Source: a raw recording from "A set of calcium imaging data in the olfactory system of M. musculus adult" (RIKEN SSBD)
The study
Two-photon GCaMP imaging in living adult mice of olfactory sensory neurons and of mitral/tufted cell dendrites in olfactory bulb glomeruli, under controlled nasal airflow. Across the collection, airflow rate, odor, dilution, and periodic versus continuous airflow are varied. Each movie is one trial.

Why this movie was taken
It is one benzaldehyde trial (1:100, from the file name) in a tracheotomized mouse with artificial sniffing, one cycle per 0.6 s (inferred). GCaMP3 reports calcium in mitral/tufted cells (dendrites in glomeruli, inferred). Both panels show the same 509 x 509 µm field, 1.99 µm per pixel. Left: fluorescence in gray. Right: dF/F against the mean of 48-53 s; black no change, red +30%, yellow +80%, white +150% or more (clipped), blue -25%, cyan -50%. There are 88 frames, 0.429 s apart, 39.9 to 77.3 s of an 81 s recording. Stimulus times are not recorded; onset near 55 s is inferred from other trials' signals. Frames are 3-frame running means, with no motion or bleaching correction; single sniffs cannot be resolved, and flicker or banding may be aliasing.

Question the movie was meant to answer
Does fluorescence in this field change around the benzaldehyde presentation, and if so where, when and in which direction?

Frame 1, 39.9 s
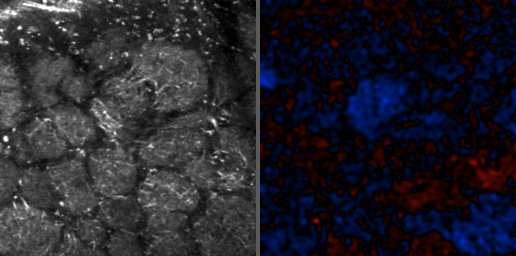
This is the glomerular layer of the olfactory bulb, where sensory axons carrying the same odorant receptor converge on rounded balls of neuropil and excite mitral and tufted cells. Here the packed glomeruli, roughly 70-150 µm across, are filled with fine GCaMP3-labelled processes, probably mitral/tufted dendritic tufts. Brighter branches run through several of them, and darker seams between them are probably occupied largely by unlabelled periglomerular cells and glia.

When these dendrites are excited, calcium enters through voltage-gated channels and NMDA receptors and GCaMP3 brightens. Local interneurons inhibit the same tufts, so an odor can also push calcium below its resting level. Benzaldehyde should therefore test which glomeruli are driven, and whether others are suppressed, while artificial sniffing keeps airflow fixed.

The circuit is now presumably before odor, but it is not perfectly still. Compared with the later reference period, calcium is about 7-9% lower in one upper-central glomerulus and in the large one at the lower corner, and 4-8% higher in two neighbors between them. Because these differences follow glomerular outlines, they probably reflect activity shared by the dendrites of each unit. In other mice, sensory axons in about half of glomeruli respond to airflow alone (cited in PMC13116878), so each artificial sniff could supply the drive. This first frame averages fewer scans than the rest, so it may simply catch single sniffs at different phases. The speckle elsewhere is noise.

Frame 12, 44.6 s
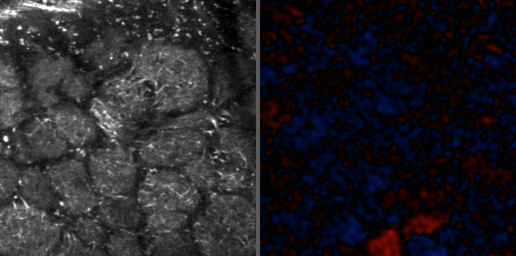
Before the inferred odor onset, mitral/tufted dendrites in individual glomeruli raise and lower their calcium on their own schedules. The upper-central glomerulus recovers from its low within about a second, reaching slightly above reference before hovering near it, and the large corner glomerulus also returns close to reference. Such quick reversal makes slow drift an unlikely cause of those lows.

Activity now appears in two small units at the lower edge. One is raised at 40.8-41.6 s, fades near 42.9 s and rises again by 44.6 s. The other, just below the glomerulus with bright branches, rises from 42.9 s and stays up, while the unit beneath it was low early on.

Dendrites within a glomerulus probably fluctuate together because they share sensory input and are coupled by gap junctions and glutamate spillover. Airflow-driven receptor input or spontaneous bursting could supply the drive; sniff aliasing may add flicker. Any benzaldehyde response must exceed this background.

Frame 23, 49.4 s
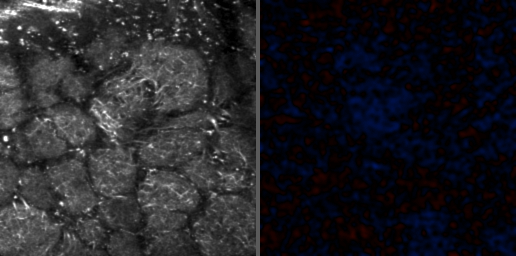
Mitral/tufted dendrites in the two active lower-edge glomeruli return to rest, so their earlier rise was a transient of a few seconds. The unit below the brightly branched glomerulus goes from clearly raised to slightly below reference within about 0.9 s, while its neighbor fades more gradually, nearing reference by about 46.8 s. The end of excitatory drive, followed by calcium extrusion and GCaMP3 unbinding, could produce these falls; periglomerular inhibition may sharpen the faster one.

Other units still fluctuate separately. The glomerulus at the very lower edge sits about 6-7% low from 45.1 to 45.9 s, while its neighbor is still raised, and returns to reference by 47.2 s. A small glomerulus nearby shifts from low at 46.8 s to mildly raised at 48.5 s. The upper-central one dips by 4-5% at 46.3 s, recovers by 46.8 s, and is mildly low again at 49.4 s. Its lows return about every 1.5 s, the beat expected when 0.6 s sniffs are sampled by 0.43 s scans, so its dendrites probably follow each artificial breath and the slow dips are an aliased trace of that rhythm.

No glomerulus holds a strong rise or fall before the inferred onset. The closing calm is partly built in, since frames from 48 s belong to the reference.

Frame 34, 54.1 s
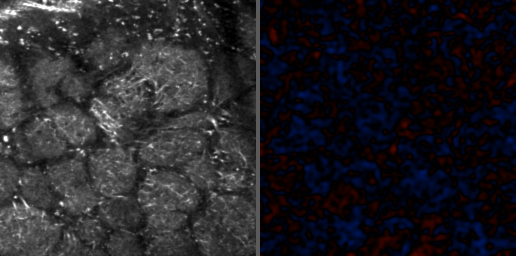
Benzaldehyde has not yet recruited any glomerulus in a lasting way, but the dendrites just below the brightly branched glomerulus become active again in brief episodes. This unit, one of the two active earlier, goes from slightly low to raised by 50.2 s, fades to below reference by 51.5 s, then rises again to a stronger peak of about +11% at 53.2 s. By 54.1 s it is only marginally raised. The rise confined to one glomerulus suggests its mitral/tufted tufts share bursts of excitation, perhaps from airflow-driven receptor input or intrinsic bursting. Because the 53.2 s rise resembles the one 3 s earlier and precedes the inferred onset, it probably isn't an odor response.

Elsewhere, weak rises and falls of a few percent form broad, shifting bands that cross glomerular boundaries. They recur at the sniff beat, so they probably show many glomeruli weakly driven by each breath and caught at different phases as the scan moves across the field, and not local circuits acting separately.

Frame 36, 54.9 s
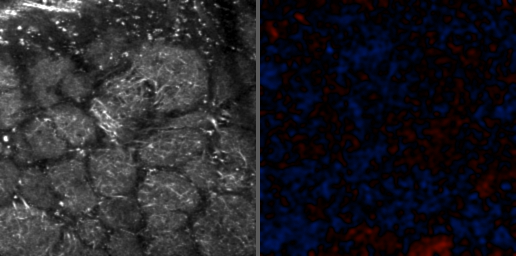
Mitral/tufted dendrites at the lower edge may be starting to respond to benzaldehyde, just at the inferred onset. Calcium rises most clearly in the glomerulus at the very edge, beneath the small unit that was intermittently active before. A weaker rise spans the small glomeruli beside it. Both regions were only faintly raised at 54.1 s and fell to or below reference at 54.5 s, so the climb takes a single frame. New receptor-axon glutamate release onto these tufts would produce such a fast, local rise, with dendritic coupling spreading it within each glomerulus.

The rise is still modest, no larger than earlier spontaneous episodes nearby, so only persistence or growth would tie it to the odor. A small patch near the branched glomerulus at the right side also brightens, less securely.

The large glomeruli elsewhere show no clear response. The broad dip across the lower-middle glomeruli at 54.5 s crossed their boundaries and weakened by 54.9 s, favoring sniff aliasing over inhibition.

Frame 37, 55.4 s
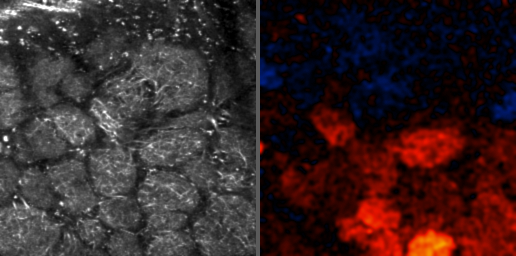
Benzaldehyde is now probably driving several glomeruli together: within one frame, mitral/tufted calcium rises well beyond any earlier fluctuation. The lower-edge glomerulus is strongest, at about +50%, strengthening the case that its 54.9 s rise was the response's beginning. The small glomeruli beside it reach about +25-28%, and the oval glomerulus below the largest upper one and the brighter member of the left-hand pair about +20%, while several neighbors rise by 8-20%.

The active areas follow glomerular outlines, as expected if receptor axons with different benzaldehyde sensitivities release glutamate onto separate tufts. The graded strengths could reflect receptor affinity as well as local inhibition. The apparent order needn't be a true sequence: the running mean blurs onset, and every active unit lies in the lower part of the field, which is probably scanned last in each pass, so an odor arriving mid-scan would appear there first.

The large upper glomeruli and the lower-left corner one are not yet raised. For the upper ones this may again be scan timing. Parts of the upper field and patches at both side edges dip by 5-8%, perhaps through interglomerular inhibition, but the dips were already faintly present, so aliasing or drift remains possible.

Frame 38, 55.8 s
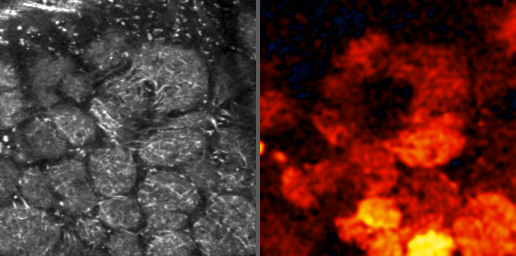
Benzaldehyde drive is deepening and spreading: mitral/tufted calcium climbs in the glomeruli already active, and units that had been near rest join in. The lower-edge glomerulus still leads, now at roughly +95%, and the brightest small glomerulus beside it nears +60%. The oval glomerulus reaches about +35%, and the large one at the lower right rises from weak to a similar level. Continued receptor glutamate release over successive sniffs probably sustains this growth, with slow GCaMP3 kinetics and frame averaging stretching the rise.

The largest upper glomerulus and a smaller one above it now rise to about +20%, and a patch at the upper right corner to about +25%. Their one-frame lag behind the lower units need not be biological, since the upper field is probably scanned first in each pass and met the odor only in the next one. Scan timing cannot explain the upper-central glomerulus, however, whose core stays near reference beside its rising neighbor. That contrast could reflect lower receptor sensitivity or local inhibition balancing excitation. The brighter member of the left-hand pair grows only slightly.

The side-edge dips vanish within one frame, offering little support for sustained interglomerular inhibition.

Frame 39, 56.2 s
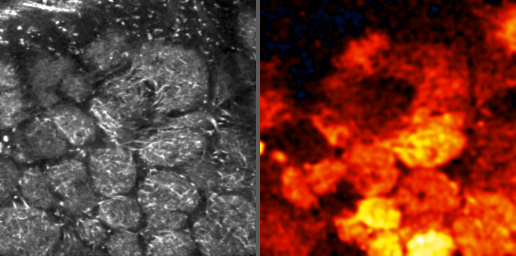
Benzaldehyde excitation is still building, but mitral/tufted dendrites gain calcium at different rates in different glomeruli. The oval glomerulus climbs fastest among the large units, from about +35% to +60%. The lower-edge leader exceeds +100%, and its small neighbor reaches about +75%. The brightly branched glomerulus and the central one beside it rise from weak to about +35%, while the large lower-right unit gains little. At the upper right corner a patch reaches about +50%, and the small upper glomerulus about +30%. Later recruitment could reflect lower-affinity receptors or slower excitation through external tufted cells; GCaMP3 lag and frame averaging also stretch the rise.

Inactive units now stand out sharply. In the left-hand pair, the brighter member climbs to about +45%, while its partner stays near reference. Just below, an upper lobe activates to about +40% beside a silent lower one, suggesting two abutting glomeruli with different receptor inputs. The core of the upper-central glomerulus also remains weak, below +10%. None falls convincingly below baseline, so inhibition may hold them down, but weak receptor input suffices.

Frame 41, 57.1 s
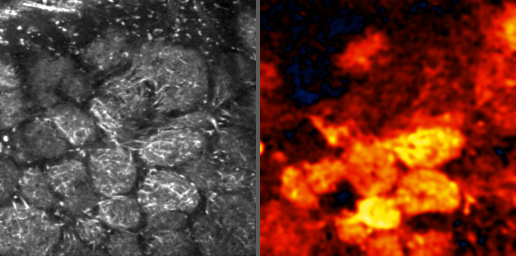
Benzaldehyde activity is splitting: mitral/tufted dendrites in some glomeruli lose calcium while others still gain it. The lower-edge leader drops from above +100% to about +35%, and the large lower-right unit returns near reference. The small unit beneath the brightly branched glomerulus and the largest upper one also fall. Meanwhile the branched glomerulus climbs to about +60%, the oval reaches about +70%, and the brightest small glomerulus still edges up, to above +80%. The upper-right corner patch peaks near +70% at 56.7 s.

Fading receptor drive or periglomerular feedback inhibition could end the early responses, while weaker or slower input still recruits others. Because falling and sustained units lie side by side, uniform signal loss is unlikely. The falls do cluster along the lower edge and upper field, however, leaving the middle untouched, as a scan that caught one strong sniff there and not the next would produce. Sniff aliasing may therefore exaggerate them; a rebound would favor rhythmic drive over termination.

The silent lower lobe is back at about reference beside its still-active upper neighbor, so it took almost no part in the excitation.

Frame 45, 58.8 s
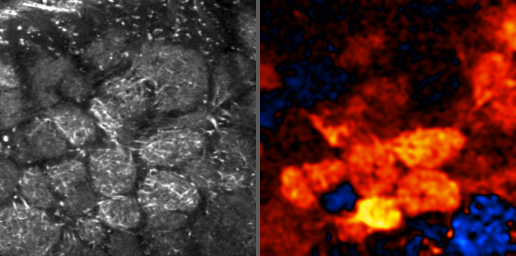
Benzaldehyde now leaves some mitral/tufted dendrites with less calcium than before the odor, while neighboring ones stay active. The large lower-right glomerulus, near reference at 57.1 s, begins dropping by 57.5 s and is about 12% below it by 58.4-58.8 s. The silent lower lobe deepens to a similar level.

Both dips follow glomerular outlines and last several frames beside excited units, so bleaching or flicker fits poorly. The lobe was never clearly excited, making lateral inhibition through periglomerular or short-axon cells plausible. The lower-right unit was excited first, so feedback inhibition, after-hyperpolarization or loss of ongoing drive could contribute.

The lower-edge leader falls to about +15% by 57.5 s and nears reference by 58.4 s without rebounding, favoring a true end to its response. The largest upper glomerulus also returns to reference, whereas the upper-central one, quiet at first, settles at a weak but steady +12-15%, as if driven by slower input. The oval and branched glomeruli decline gradually, to about +50% and +43%, units along the right edge hold about +30-50%, and the brightest small one stays strongest, near +75%, probably reflecting more persistent receptor input.

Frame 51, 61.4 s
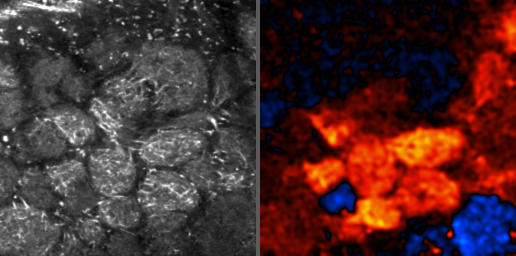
Benzaldehyde excitation is being trimmed glomerulus by glomerulus while suppression persists elsewhere. The small left-hand glomerulus beside the active upper lobe loses most of its signal, falling steadily from about +40% to +10%, yet the abutting lobe stays active and even strengthens slightly at 61.4 s. This split suggests that the mitral/tufted dendrites of each unit follow separate inputs, with receptor adaptation or intraglomerular inhibition probably ending one response sooner. The steady fall doesn't resemble sniff aliasing.

The brightest small glomerulus drops from roughly +75% to +50%, leaving it about level with the oval one, which barely declines. Such persistence could mean odor drive continues, though slow circuit activity might outlast it.

The lower-right glomerulus and silent lobe remain suppressed and deepen slightly, to about -14%, even as some excited neighbors weaken. Suppression therefore doesn't simply track nearby excitation; sustained interneuron inhibition or lost tonic drive fits better. Weak upper-field dips wax and wane, and remain uncertain.

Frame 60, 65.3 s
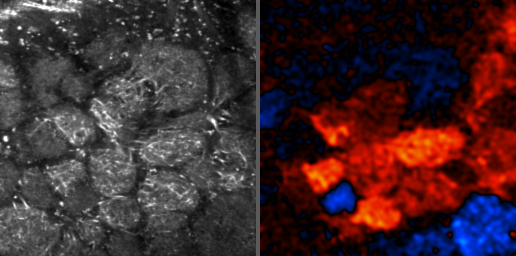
Benzaldehyde excitation is fading at different rates, with mitral/tufted dendrites in some glomeruli losing calcium much faster than in others. The branched glomerulus falls from about +32% to +20%, the central one weakens to about +25%, and the brightest small glomerulus from +50% to +37%. The oval slips only to about +40%, while the active upper lobe holds near that level. Small ups and downs at the sniff beat ride on these trends. Unequal receptor adaptation or local inhibition could explain the spread, while slow network excitation may sustain the strongest units; without stimulus times, persistent odor drive cannot be separated from after-activity.

Suppression does not recover, and it spreads. The lower-right glomerulus and silent lobe reach about -17%, and the lower-edge leader, so strongly excited at onset, sinks from reference to about -9%. Continuing inhibition, adaptation of its receptor input or lost tonic drive could all keep these tufts below rest.

The largest upper glomerulus, excited earlier, now stays 4-5% below reference throughout, with a boundary against its mildly raised neighbor. The dip is small but exceeds its pre-odor fluctuation, so weak suppression is probable, though drift could contribute.

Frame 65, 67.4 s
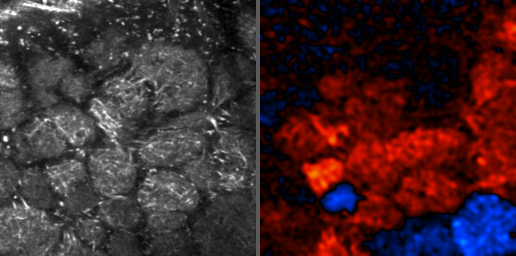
Excitation in the mitral/tufted network is now reorganizing abruptly, as might happen if benzaldehyde delivery were ending. The oval and brightest small glomeruli hold near +40% and +30% until 66.6 s, weaken at 67.0 s, then drop to about +20% and +13% at 67.4 s. A shared loss of receptor glutamate release would explain these near-simultaneous falls better than separate slow adaptation, though the stimulus offset is unrecorded. The active upper lobe stays near +37%, so slow circuit excitation or lingering receptor input may outlast the change there.

Meanwhile, dendrites in the long-silent partner of the left-hand pair rise to about +14%, a small lower-edge unit reaches roughly +25%, and weak suppression in the largest upper glomerulus largely lifts. Release from inhibition, or an off-response, could produce these rises, but they appear mainly in the last frame and sniff aliasing is possible.

The lower-right glomerulus and silent lobe remain near -20%, so their suppression has not ended with neighboring excitation.

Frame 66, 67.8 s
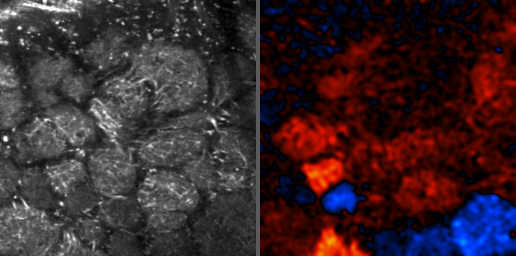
Mitral/tufted excitation continues to collapse in the oval glomerulus while different dendrites gain calcium, strengthening the case for a change in odor drive. The oval unit falls from about +20% to +10%, so its drop at 67.4 s was not a one-frame dip. Loss of receptor glutamate release, followed by calcium extrusion, could produce this, though tissue around it also fades across glomerular boundaries, so sniff aliasing may add to the fall.

The small lower-edge unit climbs further, to roughly +45%, and the formerly silent member of the left-hand pair reaches about +20% as its partner weakens. Their growth against the general decline favors an off-response or release from inhibition over uniform flicker, although frame averaging could stretch one brief burst across both frames.

The active upper lobe holds near +35%, and the adjoining lower lobe and lower-right glomerulus stay suppressed. Whatever sustains these states is not yet following the oval unit's decline.

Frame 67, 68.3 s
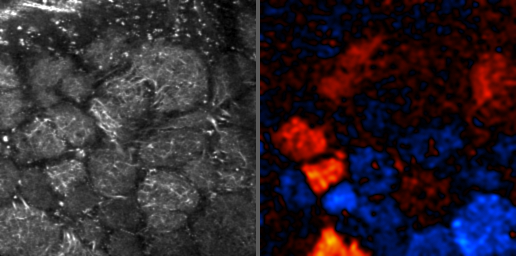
Most mitral/tufted dendrites in the middle of the field now lose the last of their benzaldehyde-evoked calcium, and some fall below their pre-odor level. The oval glomerulus goes from about +10% to roughly -5%, the central one and the formerly brightest small one also dip, the brighter member of the left-hand pair drops to near reference, and the branched glomerulus fades to about +5%. With receptor drive gone, after-hyperpolarization or lingering periglomerular inhibition could produce such an undershoot. The fall hits middle and lower units within one frame but spares upper ones, where a right-edge glomerulus and a small unit near the top remain at about +13-17%. The upper field is probably scanned first in each pass, so this boundary may mark an offset arriving mid-scan and not a difference between glomeruli.

The formerly silent member of the left-hand pair still holds about +20%, and the small lower-edge unit about +50%. Their persistence through a wide decline strengthens the case for an off-response or release from inhibition over uniform flicker. The active upper lobe also stays near +35%, while the adjoining lower lobe, at about -23%, and the lower-right glomerulus remain suppressed, so those states still outlast the shared decline.

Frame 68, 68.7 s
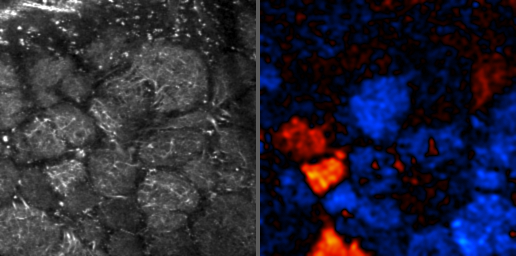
Mitral/tufted dendrites across the upper and side parts of the field now lose calcium together, most visibly in the upper-central glomerulus beside the largest upper one. This unit goes from near reference to about -18% in one frame, filling its outline, while the large neighbor only slips from slightly raised to near reference. It is not alone: glomeruli at the right edge fall to roughly -10 to -18%, one at the left edge to -10%, and the small upper unit from about +13% to reference. Middle units made the same move a frame earlier, so this is probably the upper field's view of one shared loss of odor drive, delayed by scan order. The upper-central unit was only weakly excited during the odor, so its deep undershoot suggests lost tonic airflow-driven input or periglomerular inhibition as well as the end of excitation.

The formerly silent member of the left-hand pair weakens slightly, to about +15%, whereas the small lower-edge unit stays near +45% and the active upper lobe strengthens to about +43%. The lower lobe and lower-right glomerulus, near -20% and -17%, change too little to call recovery.

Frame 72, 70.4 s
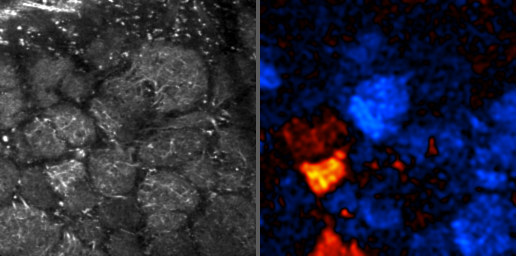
Mitral/tufted dendrites in the upper-central glomerulus stay suppressed and lose more calcium. The low fills the same outline throughout and deepens from about -18% to -24%, most visibly along one flank. It does not stand alone: units at the left and right edges hold about -15 to -20%, and the small upper glomerulus and the formerly brightest small one sit near -11%. Such persistence makes sniff aliasing unlikely; sustained periglomerular inhibition or lost tonic receptor drive fits better. Its start at the probable odor offset, in several glomeruli at once, suggests an aftereffect, and it is far larger than the few-percent dips this unit showed earlier. In other mice, mitral/tufted dendrites also show odor-offset activity, distinct from the response during odor, that lasts several seconds (PMC13066794).

The units suppressed during the odor are recovering instead: the lower lobe climbs steadily to about -11%, and the lower-right glomerulus eases slightly, to about -14%. The abutting active lobe meanwhile strengthens to about +55%, so inhibition driven simply by that neighbor's activity cannot explain the lower lobe's state. The active lobe may have persistent receptor input or slow excitation of its own.

The late-rising units now decline, the small lower-edge one to about +27% and the formerly silent left-hand one to roughly +9%, consistent with transient off-responses or release from inhibition.

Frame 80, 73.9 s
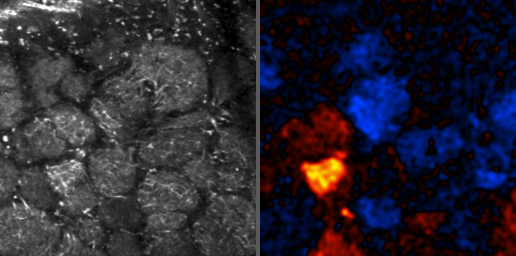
Mitral/tufted dendrites in the lower-right glomerulus are released from their long suppression, several seconds after the probable end of benzaldehyde drive. Their calcium climbs from about -14% to reference by 73.0 s, and the right-edge side rises to roughly +8% by 73.4-73.9 s. The silent lobe also reaches reference, at about 72 s, so lost tonic input may be returning or interneuron inhibition waning. The small unit beneath the branched glomerulus rises to about +13% by 71.7 s, fades by 73.0 s and rises again, perhaps resuming its pre-odor bursts.

The oval glomerulus slides further, to about -8 to -10% throughout its outline. Its undershoot thus lasts well beyond any single sniff phase, favoring after-hyperpolarization or reduced drive. The formerly brightest small glomerulus stays near -10% as well, and units at the left and right edges remain low, while the upper-central low begins to ease, to about -16%.

The active lobe strengthens slightly, to just above +60%, pointing to its own persistent excitation, and the small lower-edge unit keeps fading, to about +18%.

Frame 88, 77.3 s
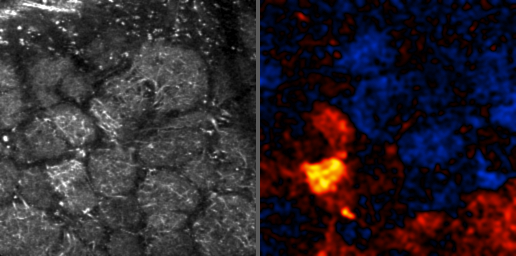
Mitral/tufted dendrites in the lower-right glomerulus do not stop at their pre-odor level as suppression ends. Their calcium overshoots, spreading across the unit from 74.3 s, peaking near +20% at 76.0 s, higher toward the right edge, and easing to about +13%. The silent lobe, the other unit suppressed through the odor, overshoots too, to about +13%. Post-inhibitory rebound or renewed airflow-driven receptor input, as interneuron inhibition wanes, could explain this. Several seconds' persistence argues against flicker, although weaker rises along the lower edge cross glomerular boundaries, so shared input may contribute.

Other suppressed units recover unequally. The formerly brightest small glomerulus reaches reference by about 76.0 s, and the upper-central low eases to roughly -5 to -10%, while the oval glomerulus, the small upper one and units at the right edge remain near -10%.

The brighter member of the left-hand pair strengthens to about +17-25% as its partner falls to near reference, so they still diverge. The active lobe holds near +65%. Benzaldehyde is thus followed by long, glomerulus-specific aftereffects in both directions, and the network has not returned to its pre-odor state.

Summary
Olfactory receptor axons excite mitral/tufted dendrites within separate glomeruli, while local interneurons can inhibit them. GCaMP3 reports the resulting dendritic calcium. Before 54 s, a few glomeruli showed brief rises of 10-15%, over weaker fluctuations at the beat expected from sniff-locked activity. From 54.9-55.8 s, calcium rose across most of the field, exceeding +100% in the lower-edge leader at 56.2 s; lower units led upper ones by about one frame, probably because they are scanned later in each pass. Responses then diverged. The leader lost its signal by 58.4 s and later sank below rest, whereas the oval, branched and brightest small glomeruli stayed active for much longer. The lower-right glomerulus and a small lobe fell below reference from about 58 s, by 10-20%. Between 67.0 and 68.7 s most remaining responses collapsed, probably as odor drive ended. Several glomeruli then undershot, the upper-central one to -24%, while a few others rose. The long-suppressed units recovered by about 73 s and overshot. At 77.3 s one lobe remained strongly active and the oval unit sat below reference. Receptor input, adaptation and local inhibition probably shape these differences, but the movie cannot separate them.

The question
Partly answered. Fluorescence clearly changes in both directions, glomerulus by glomerulus, around the presumed benzaldehyde presentation. The 39.9 s frame shows only weak background differences. At 55.4 s, increases fill the lower-edge, small neighboring, oval and left-hand glomeruli. By 58.8 s, increases are widespread, including at the right edge, while the lower-right glomerulus and small lobe lie below reference. The 68.3 s frame shows middle excitation lost, suppression continuing and late-rising units active; at 70.4 s roughly a third of the field lies below its pre-odor level, and the 77.3 s frame shows lasting aftereffects. Tissue position stayed stable and weakly responding regions near the top stayed close to reference, so movement or bleaching does not explain these changes. Because odor times are unrecorded and this is a single trial without a blank, latency, offset and strict odor dependence remain unproven.

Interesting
1. Two abutting lobes behave oppositely: the upper stays excited through 77.3 s, reaching about +65%, while the lower is suppressed from about 58 to 71 s, as deep as -23%, then ends mildly raised. They may be separate glomeruli with different receptor inputs. The opposition during odor is clear, its cause uncertain. Receptor-tagged axons, presynaptic glutamate imaging and GABA blockers would test this.

2. The lower-right glomerulus passes from excitation to suppression lasting over ten seconds, then to a rise of about +20% at 76.0 s, and the suppressed lobe also overshoots. This could be inhibition followed by rebound, or interrupted and renewed airflow-driven input. I am confident of the sequence, less so that the overshoot is a rebound, since neighbors also rise weakly. Repeated odor and blank trials, with interneurons silenced, would help.

3. When the odor response ends, glomeruli change state in ways their odor response does not predict. The upper-central one, only weakly excited, undershoots most, and the left-hand pair exchanges activity, one member active early, its partner near 68 s, then the first again by 77.3 s. In awake mice, mitral/tufted offset patterns were inverted relative to odor patterns (PMC13066794); here the two maps are nearly uncorrelated. Off-responses or reciprocal inhibition could explain the changes, but spontaneous activity remains possible. Varying odor duration, with valve times recorded, would show which of them follow offset.

